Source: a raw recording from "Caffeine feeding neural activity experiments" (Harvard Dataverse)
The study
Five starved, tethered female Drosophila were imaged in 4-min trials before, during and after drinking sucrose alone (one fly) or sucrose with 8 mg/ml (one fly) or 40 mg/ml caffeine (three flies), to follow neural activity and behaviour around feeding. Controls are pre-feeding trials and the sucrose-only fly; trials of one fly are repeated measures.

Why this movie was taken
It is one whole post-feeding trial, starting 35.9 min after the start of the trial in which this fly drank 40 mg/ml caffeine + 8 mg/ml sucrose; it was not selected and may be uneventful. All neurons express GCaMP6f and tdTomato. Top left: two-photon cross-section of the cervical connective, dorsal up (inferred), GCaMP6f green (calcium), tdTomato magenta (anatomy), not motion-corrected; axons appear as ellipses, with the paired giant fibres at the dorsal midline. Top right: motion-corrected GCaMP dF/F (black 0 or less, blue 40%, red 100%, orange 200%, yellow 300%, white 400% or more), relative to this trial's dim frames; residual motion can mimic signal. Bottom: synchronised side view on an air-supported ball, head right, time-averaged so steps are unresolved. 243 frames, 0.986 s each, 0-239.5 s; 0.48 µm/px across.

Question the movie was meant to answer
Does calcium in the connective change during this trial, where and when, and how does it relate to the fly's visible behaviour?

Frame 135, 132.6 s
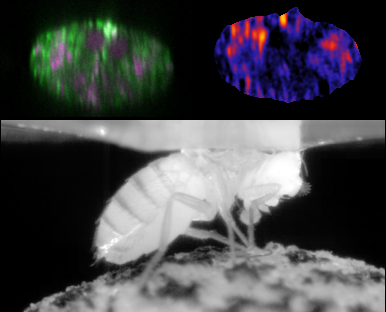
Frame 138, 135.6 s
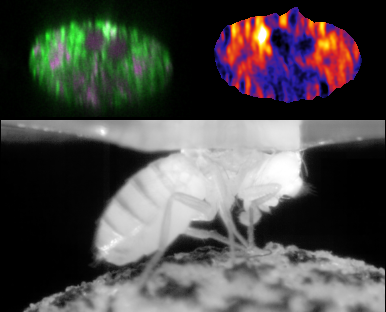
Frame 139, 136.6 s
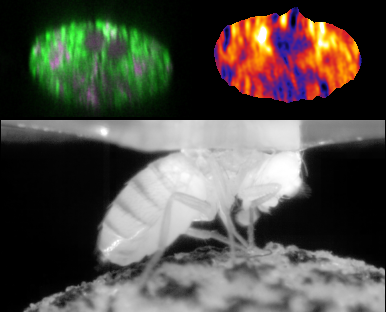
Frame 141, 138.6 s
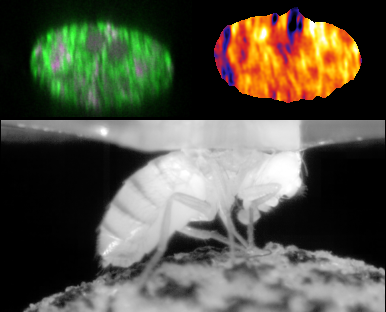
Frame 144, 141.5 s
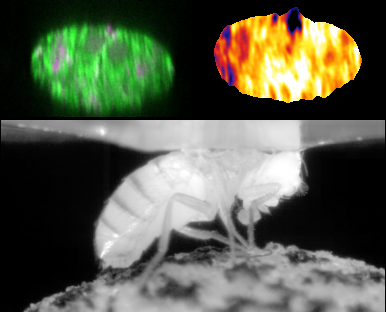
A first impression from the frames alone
A sequential, near-total calcium surge crosses the connective in about 10 s while the fly stands. Seen: discrete dorsolateral axon groups brighten at 130.6-132.6 s, both halves join by 136.6 s, the ventral midline and giant fibres follow by 138.6-141.5 s, and the section peaks near 144 s with much of it above 400%. Raw GCaMP rises while tdTomato landmarks stay in place, and the legs stay planted. Established: synaptic relay is far faster than this, and descending commands normally engage subsets of axons. From memory, the source study reports waves of activity after caffeine, so a wave itself may not be new; its mechanism and internal order are what need explaining. Inference: depolarization inherited from a travelling event in brain or nerve cord neuropil, a neuromodulator, or caffeine-driven store release.

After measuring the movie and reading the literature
Known caffeine wave sweeps a fly's neck connective
In one trial, about 38 minutes after the start of a very high caffeine feed, calcium rose several-fold in nearly all the axons between a fly's brain and nerve cord over about ten seconds, matching a wave the authors already published; its cause is untested.

The cause of this surge cannot be tested here: there is no neuropil, voltage or potassium signal, no drug block, no sucrose-only movie and no second late high-dose trial. What can be said is that 1 of 1 late high-dose trials contains a real surge that the source paper already describes.

For two minutes the connective shows only small calcium fluctuations and flashes at the dorsal midline. From about frame 133 dorsal and lateral axon groups brighten on both sides, then ventral groups, the ventral midline and the giant fibres. Raw green peaks at frame 146, 3.1-fold above its earlier level. Half-rise spreads over about 5.5 s and mirrors left to right. Both giant fibres peak last and fall 23-32 frames later than other regions, but they do not rise later than the ventral midline, and dorsomedial axons do not lead dorsolateral ones at half-rise.

Could processing have made it? The rise is in raw green, before dF/F, and survives registration at 2.4- to 5.8-fold. Averaging 16 scans and 3x3 binning cannot create it, but they hide order finer than about 1 s. Because F0 comes from the trial's dim frames, dF/F values depend on the baseline chosen. The section shifts by several pixels during and after the surge, correcting the first reader. The red gain of 26% follows green and not anatomy, as bleed-through would.

The legs look planted. Head movement exceeds anything earlier in the trial, and abdomen and proboscis match its top 2%, but leg-region change is ordinary and movement follows calcium onset. Afterwards abdomen and proboscis movement halves; the head changes little.

None of 4 other movies shows a surge (mean dF/F at most 53%). They are two unfed trials, one low-dose and one at 19 min, so they support absence there and do not test repetition.

Hermans et al. 2022 (opened) report waves across the whole connective only after high caffeine and more than 29 min after feeding, in a rigid fly making micromovements, ending in long giant-fibre activity. This trial starts at 35.9 min and fits, apart from the dorsal sub-order. I could not view the figures.

Mechanism is inference. I favour mass firing or depolarization imported from neuropil, by analogy with fly potassium surges and slow locust spreading depolarization; store release is not excluded.

One lead is not in the passages I read: a bright dorsal-midline structure dims as the rest surges, its green/red falling from 1.43 to 1.05, below every earlier frame. It is one edge structure in one trial, during a tissue shift. Interest is low because the main finding is published.

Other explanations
1. Caffeine-driven release from internal stores: about 0.25. For: the authors raise it, while calling it perhaps unlikely after ingestion. Against: bilaterally ordered recruitment and coincident movement suggest firing, though neither excludes release. Untested.
2. Terminal cell-death event: about 0.1. For: the authors say high-dose animals did not recover. Against: green returns to baseline and below by the end (34 against 41 units), and the authors saw several waves in some flies.
3. Neuromodulator-driven state change: about 0.1. No test here bears on it.
4. Motion, focus or display artefact: about 0.02. Against: the rise survives registration and is 2.4- to 5.8-fold in raw green. The tissue shift does coincide with the surge, so small-structure details are less secure than the whole-section rise.
5. Ordinary walking or descending command: about 0.02. Against: legs look planted, and movies with far more side-view movement reach at most 53% mean dF/F.
6. Order from axon-size or indicator kinetics: open for the giant fibres, about 7-8 um across in this image, whose late peak and slow decay slow loading and clearance could produce.

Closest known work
Nearest: PMC9411199 (opened): same dataset and phenomenon, dose, time window, extent, broad dorsal-to-ventral order, giant-fibre persistence and rigid pose. Differs: here dorsomedial does not lead dorsolateral at half-rise and giant fibres rise with the ventral midline. Left as new, because not seen in the passages read: dorsal-tip dimming, tissue shift and reduced movement after the wave, each in one trial.
PMC3236231 (opened): ouabain-treated Drosophila show repeated comas and surges of extracellular potassium in the brain. Same: transient CNS-wide event under a toxic challenge. Differs: potassium electrode, different drug, brain only, propagation not measurable.
PMC5579280 (opened): spreading depolarization in cold locusts, about 1.8 mm/min in ganglion neuropil, said not to propagate into connectives. Differs: species, trigger, field potential and not calcium.

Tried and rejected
Focus, motion or laser change as the source of the rise: rejected by registered raw green, bleed-through regression and preserved anatomy. Saturation: about 1% of raw green pixels, up to 3% in one region; the dF/F display clips at 400%, so its peaks are lower bounds. Giant fibres last to rise: not supported at half-rise, supported at peak. Dorsomedial before dorsolateral: not supported at half-rise. Smooth front: 45% of variance, so no wave speed is claimed. Leg movement distinctive in the surge: not supported. Uniform later quiet: not supported for the head (0.86). Dorsal-tip dimming as motion only: it survives registration, and before the surge green/red hardly tracks vertical shift (r = -0.23), but an out-of-plane shift is not excluded. Searches for insect calcium waves after caffeine gave no match beyond the source paper; weak evidence.

